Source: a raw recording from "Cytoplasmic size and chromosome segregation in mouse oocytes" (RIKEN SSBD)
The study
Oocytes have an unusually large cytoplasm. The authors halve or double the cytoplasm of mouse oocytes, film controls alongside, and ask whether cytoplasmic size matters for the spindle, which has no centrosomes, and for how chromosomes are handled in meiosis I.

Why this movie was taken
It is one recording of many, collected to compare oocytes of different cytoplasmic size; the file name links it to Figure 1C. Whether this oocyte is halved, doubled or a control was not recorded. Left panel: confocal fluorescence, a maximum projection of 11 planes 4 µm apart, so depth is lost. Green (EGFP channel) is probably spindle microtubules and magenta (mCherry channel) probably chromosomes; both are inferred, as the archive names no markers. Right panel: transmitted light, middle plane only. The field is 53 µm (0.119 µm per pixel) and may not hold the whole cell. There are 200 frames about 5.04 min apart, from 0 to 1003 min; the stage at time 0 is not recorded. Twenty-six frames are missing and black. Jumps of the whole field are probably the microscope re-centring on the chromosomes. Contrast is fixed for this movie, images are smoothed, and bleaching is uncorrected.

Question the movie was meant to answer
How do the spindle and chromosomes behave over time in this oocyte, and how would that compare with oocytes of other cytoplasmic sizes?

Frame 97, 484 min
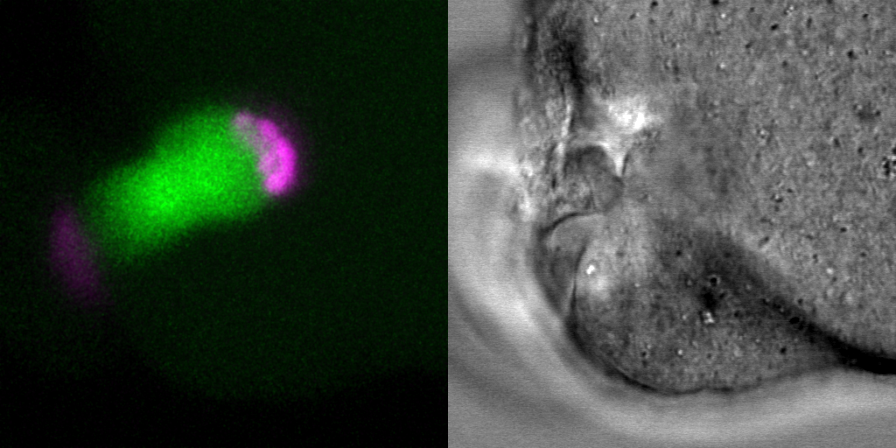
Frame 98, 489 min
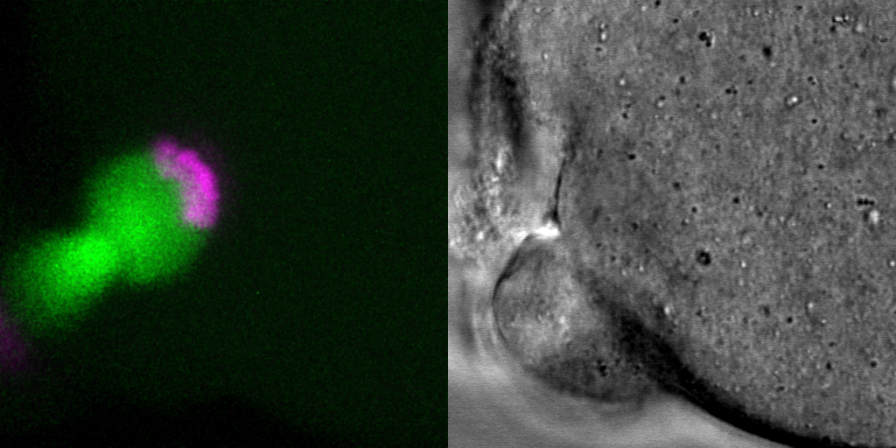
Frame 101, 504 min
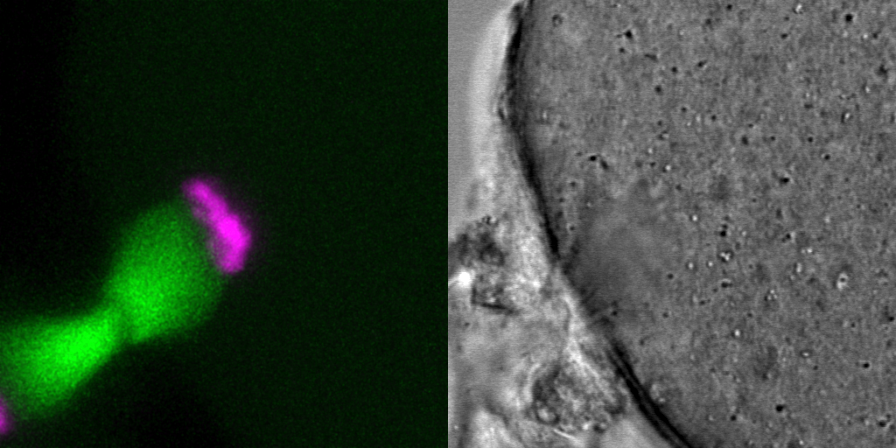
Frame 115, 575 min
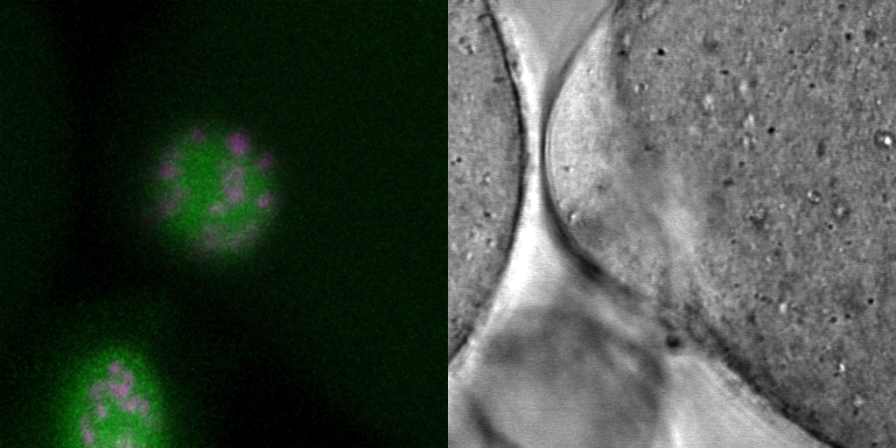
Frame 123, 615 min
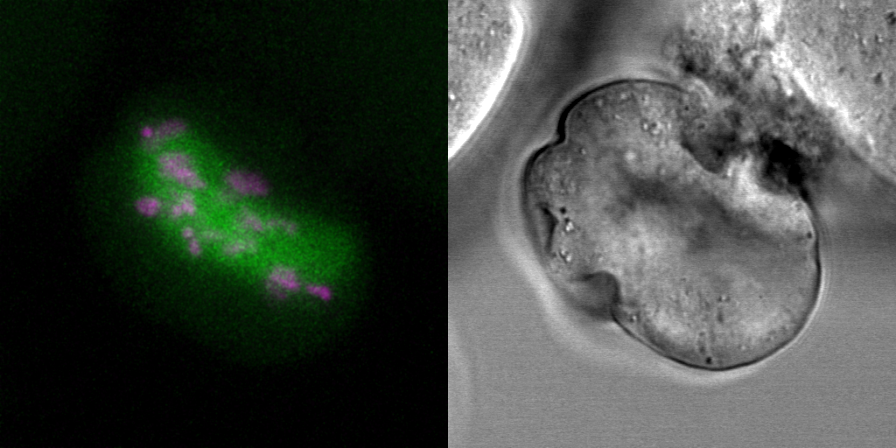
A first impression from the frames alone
Sister cells give a within-movie size comparison: the smaller cell has a brighter microtubule mass and an elongated one earlier. Seen: at 575 min the polar-body microtubule mass, at the field edge, is clearly brighter than the oocyte's dim 15 µm ball. Earlier notes record the polar-body mass at about 37 µm by 585 min, while the oocyte's was still a ball at 580 min. Inference: two cytoplasms from one cell, at the same age and in the same frames, may build spindles differently, which is close to the study's own question. A smaller volume might concentrate chromosome-derived signals, or the polar body may have inherited more microtubule material. Depth, tilt and unequal inheritance of MTOCs are serious confounders.

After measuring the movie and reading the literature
Polar-body spindle varies in length; brightness is optical
The polar body's spindle mostly looked brighter than the egg's because the microscope had re-centred on it, and it was not shown to lengthen sooner, but in the one recording that kept both cells in view the egg's spindle held a steady length while the polar body's swung between about 13 and 41 µm.

The first reader proposed that after division the small polar body made a brighter spindle and lengthened it sooner than the oocyte. Two tests this needs cannot be made here: depth is lost in the projections, and the oocyte leaves the field before its spindle is seen to lengthen. In the only recording where timing can be compared, the result goes against the claim.

Brightness. The polar body reads 32.4 and the oocyte 25.7 at 575 min, so the difference is in the pixels. But at 554-564 min the order was reversed, and as the field moved to the polar body the oocyte's microtubules and chromosomes dimmed together. Each cell's best frames nearly agree, 25.3-25.8 for the oocyte and 24.9-27.8 for the polar body. Two results count the other way: frame 110 shows the polar body brighter before re-centring, and L6 keeps a ratio of 1.11. Most of the difference is therefore probably optical; a small real one is possible.

Timing. The polar body's spindle is 38 µm long at 585 min, and the oocyte's mass was a 12-14 µm ball at 580 min. No frame holds both whole, and the ball may be a spindle seen end-on. In L6 both lengthen together to 25 µm over 30 minutes: earlier elongation, 0 of 1 pairs.

What remains. After that shared start, the L6 oocyte spindle holds its length (coefficient of variation 0.035) and the polar body's does not (0.32): it reaches 41 µm, then 16 µm eight frames later. It is longer than the oocyte's in only 25 of 71 frames, so it is unsteady rather than simply long. Its chromosomes are more widely spread in 66 of 71 frames, although some gather centrally late. This is one pair. All three polar bodies seen had a mass of at least 37 µm at some time, but in L23 this happened while the polar body was pinching in two, and in the main movie the cell was dumbbell-shaped at that moment. Tilt in a projection could add to apparent swings.

In the main movie spindle length follows cell length (Spearman 0.82; changes 0.74; largest shifted null 0.33), in one polar body. Direction is untested, and in L6 the spindle shrank while the cell was still elongated.

Cell volume as the cause is untested: size, shape, division attempts, inheritance and decline all differ between the two cells. The nearest paper opened, PMC4757572, changes volume in mitotic mouse blastomeres. The source paper could not be opened; its abstract does not mention this comparison. Original z-stacks of recordings that keep both cells in view would decide it.

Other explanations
A) Small volume concentrates chromosome-derived signals, giving more microtubules: a large effect is contradicted by near-equal best-frame values (1 pair) and by L6 and L23; a roughly 10% effect in L6 remains. In L6 the area-integrated PB signal is lower (about 3.1-4.8 v 4.9-8.8 thousand units from frame 121), a projection measure only. 12%.
b) PB inherits more microtubule material: for, the outer half of the midzone is brighter at frames 103-107 (peaks 67-75 v 55-58, some saturated pixels) and L6 halves at splitting are 27 v 20; against, L6 levels to about 24 v 24 within two frames and the outer half lies in clearer optical conditions. 12% as a lasting cause.
c) The oocyte ball is a spindle seen end-on, 45%: chromosomes lie round its rim. Or it is truly slower; not decidable.
d) PB decline or attempted division: L23's PB furrows and splits as its mass lengthens, and the main PB is dumbbell-shaped at 585 min when its spindle is longest. 35% as a contributor to long lengths.
e) The spindle pushes the cell, not the reverse: fits the main-movie correlation equally well. In L6 the spindle shrinks to 16 µm while the PB is still elongated, which counts against cell shape alone setting length. 35%.

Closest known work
Nearest opened: PMC4757572 (passages). 2-cell mouse blastomeres with altered cell volume and nucleus-to-cytoplasm ratio; same question of volume and spindle length, but mitotic, manipulated, and without a polar body. Left as new: a paired time course of oocyte and PB spindles, in one pair.
PMC7253481 (passages): MI and MII oocytes use different spindle bipolarization routes; no PB-versus-oocyte spindle comparison in the passages returned.
PMC7341875 (passages): spindle length affects division asymmetry and so polar-body size; the passages do not treat the spindle formed later in the PB.
PMC11165716 (not opened; search abstract): in strongly elongated Drosophila epithelial cells the spindle adapts its length to the cell.
PMC8774166 (not opened; search abstract): review of spindle scaling with cell size.
The search covers titles and abstracts of open papers only.

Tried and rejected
My first draft said chromosomes in the L6 PB stay scattered: too strong, since some gather centrally late. It also said L23 shows no long PB spindle: true only of the overlap; it reaches 38.5 µm later while the PB splits. First cell outline (rho 0.91) was too small and partly the spindle's own glow; replaced in a check. Cell-shape coupling gave no usable frames in L23 and was not measured in L6, where the PB overlaps oocyte glow. Bleaching was not corrected. Maximum projection adds rather than removes doubt: it hides tilt, so spindle lengths are minimum lengths and swings in length could include tilting; it also cannot separate depth loss from true dimming. Display scaling differs between movies, so brightness was compared only within a movie. The missing black frames do not affect the measured ones.

